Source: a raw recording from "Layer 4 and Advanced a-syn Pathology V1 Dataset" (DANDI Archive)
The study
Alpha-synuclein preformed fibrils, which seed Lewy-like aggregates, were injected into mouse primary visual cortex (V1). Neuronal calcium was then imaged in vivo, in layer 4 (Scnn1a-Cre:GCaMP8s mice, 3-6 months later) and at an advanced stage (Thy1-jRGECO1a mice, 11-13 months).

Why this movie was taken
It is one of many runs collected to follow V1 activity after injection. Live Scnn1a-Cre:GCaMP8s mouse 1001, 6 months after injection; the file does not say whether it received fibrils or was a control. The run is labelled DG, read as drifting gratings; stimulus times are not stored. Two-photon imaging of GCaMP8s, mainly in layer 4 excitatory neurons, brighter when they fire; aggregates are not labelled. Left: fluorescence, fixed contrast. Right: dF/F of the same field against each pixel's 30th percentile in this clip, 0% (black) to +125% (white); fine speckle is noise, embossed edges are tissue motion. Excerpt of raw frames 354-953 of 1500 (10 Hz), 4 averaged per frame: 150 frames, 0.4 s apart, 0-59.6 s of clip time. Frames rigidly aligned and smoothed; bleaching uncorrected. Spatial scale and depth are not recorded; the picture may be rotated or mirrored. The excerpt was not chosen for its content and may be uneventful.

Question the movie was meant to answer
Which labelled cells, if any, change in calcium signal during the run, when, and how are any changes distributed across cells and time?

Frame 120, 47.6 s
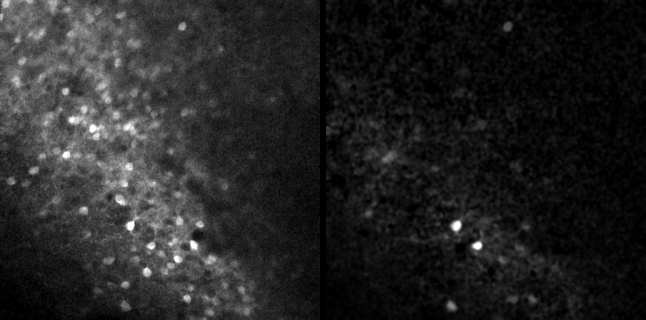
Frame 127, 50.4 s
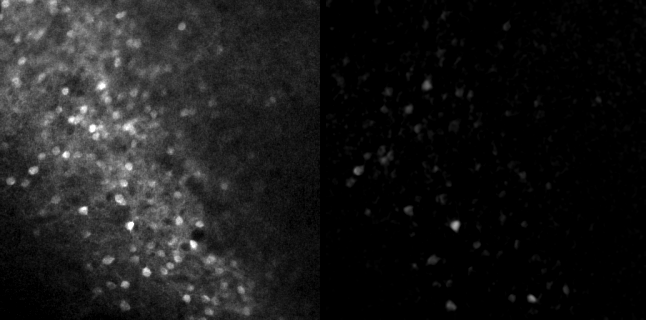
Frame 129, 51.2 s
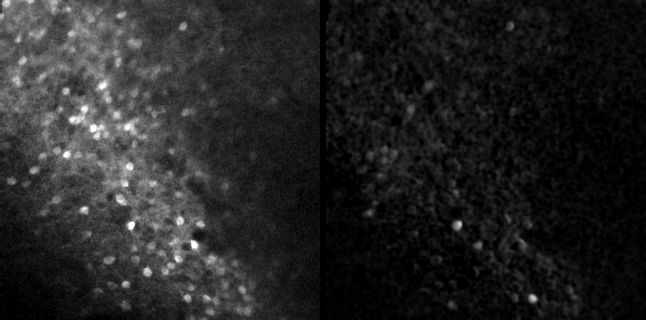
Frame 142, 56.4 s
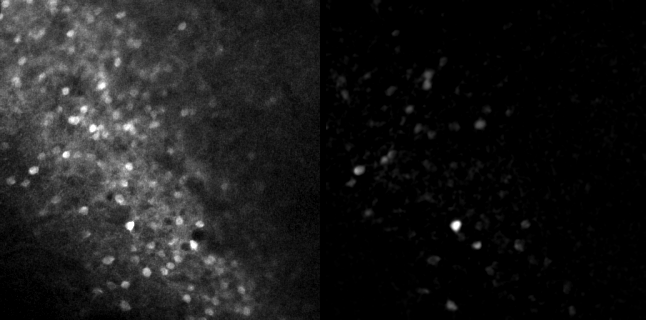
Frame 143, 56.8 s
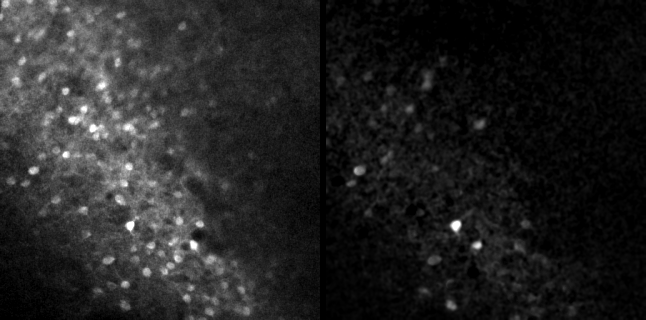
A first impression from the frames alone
A neighbouring pair peaks together three times, with the same cell dropping out first. The frames show both somata near the display ceiling at 47.2-48.4, 54.0-55.6 and 58.8-59.6 s. In the first two episodes the partner fades while the dominant cell stays bright; the clip ends before a third decline. Most other neighbours here peak separately, so the repeat and the fixed order stand out. Shared tuning, shared thalamic input or a direct connection with unequal adaptation are guesses.

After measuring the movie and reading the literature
Two nearby neurons brighten together three times
Two nearby cells in mouse visual cortex really do brighten together three times near the end of this clip, and one loses more of its signal than the other, but a fixed order of switching off is not established from two declines in a clipped, time-averaged movie.

What could not be tested comes first. The unclipped 10 Hz recording and stimulus times were not available, the same two cells are not in the other movies of this mouse, and the clip holds only two declines. Shared tuning, thalamic input, state and connection are therefore all untested.

What is seen: two neurons about 30 pixels apart brighten together in 3 of 3 late episodes, at 47.6, 54.4 and 59.2 s, and reach their troughs in the same frame in 2 of 2 declines, 50.8 and 58.0 s. The frames are well registered. Field-wide dips coincide with the troughs and probably deepen them, but the correlation survives their removal (0.55).

The statement that the partner always drops first holds on the screen (2 of 2) but not securely in the cells. The dominant cell is clipped, with up to 92% of its core pixels at the ceiling, and a capped copy of the partner falls 0.4-0.7 s late with no true delay. In rim pixels that never clip, the half-fall differs by 0.2 s in the first decline and -0.04 s in the second, where the first crossing even has the dominant cell leading by 0.7 s. Shifting the partner by one frame was detected, so this measure would see a 0.4 s lead. Against my reading, two wider rims put the partner first in both declines, an area measure does so by 0.19 s in the first, and the dominant cell resembles a forward-filtered copy of the partner (r=0.884, against 0.851 for symmetric smoothing). The dominant rim is also an imperfect proxy (r=0.75). The partner does lose more signal, 68% and 53% against 41% and 34%. A slower or more sustained dominant cell is plausible; a fixed order is not shown.

Display scaling and four-frame averaging at 0.4 s could produce or hide a lead of this size, and an excerpt ending at 59.6 s removes the third decline. They could not produce the joint peaks.

The pair is strong but not an outlier: 4th of 329 active near pairs, and only the 93rd percentile after detrending. It correlates mainly late (0.83 against 0.28 early). In their best window, 38% of near pairs reach r>=0.55, as do 27% of far pairs, and strongly correlated neighbours occur in 5 of 5 other movies, including a spontaneous run.

The nearest paper I opened, PMC4040453, reports higher noise correlation between closer mouse V1 cells; PMC4974656 reports weak clustering of tuning. Single cells rarely recruit neighbours (PMC5911487). Only the unequal decay of one pair would be new, and it is unproven. No source paper was found, and the injection group is not stated, so nothing here bears on fibrils.

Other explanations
1. Real fixed order (B faster or adapting sooner): about 0.25. For: the measurements listed as against above. Against: 2 declines only; A's first crossing comes earlier in episode 2 (-0.72 s); differences mostly near one 0.4 s frame.
2. Direct connection A to B: about 0.03. Against: A is often active without B (about 4, 7, 9 and 32 s), early rim r=0.28; single-cell stimulation recruits <0.75% of L2/3 neighbours (PMC5911487), though L4-to-L4 was not tested there.
3. Focus or whole-field brightness as sole cause: about 0.07. For: troughs at 50.8, 56.4 and 58.0 s coincide with field dips, so they are probably deepened. Against: the field median moves only 106-128 while B changes about threefold; r=0.55 survives regression.
4. Optical bleed-through or neuropil: about 0.03. Somata about 30 px apart, annulus subtracted.
5. Pair picked by eye from many: about 0.35 that it is unremarkable. 38% of active near pairs and 27% of far pairs reach r>=0.55 in their best 38-frame window; 22% and 17% reach three joint peaks.
6. Fibril-related synchrony: not testable, injection group not stated.
Rivals 1, 3 and 5 can hold together, so these do not sum to 1.

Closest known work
Nearest: PMC4040453 (opened by keyword): mouse V1 two-photon, noise correlations higher for closer cells. Same: correlated neighbours. Differs: population statistics, no fibrils, no decay order. Left as new: only the unequal decay of one pair, which is not established.
PMC4974656 (opened by keyword): weak spatial clustering of tuning in mouse V1. Same: neighbours can share tuning. Differs: stimulus timing known.
PMC5911487 (opened by keyword): single-cell stimulation rarely recruits neighbours; L2/3 targets.
PMC7092962 (opened by keyword): about 90% of layer 4 neurons respond to gratings, so co-activity is expected.
PMC8643497 (opened by keyword): striatal fibrils raise pairwise correlation in S1 layer 2/3 during whisking, not when stationary; different area, layer and injection site.

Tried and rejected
- Uniqueness by three events: only B qualified among 31 ROIs within 55 px and 2 of 187 overall, but A itself failed this z-score test (clipping, high floor), so it is not evidence of uniqueness.
- Lag correlation: maximum at 0 s (0.81), skewed to B earlier (0.77 at -0.4 s, 0.51 at +0.4 s), compatible with a slower A.
- Strict joint-peak count gave 2, not 3, for this pair, as the last peak is cut by the clip end.
- Earlier joint rises near 17, 26, 36 and 39 s: too small and few for order.
- Claiming that clipping explains all of the order: dropped after the rim variants and filter control.

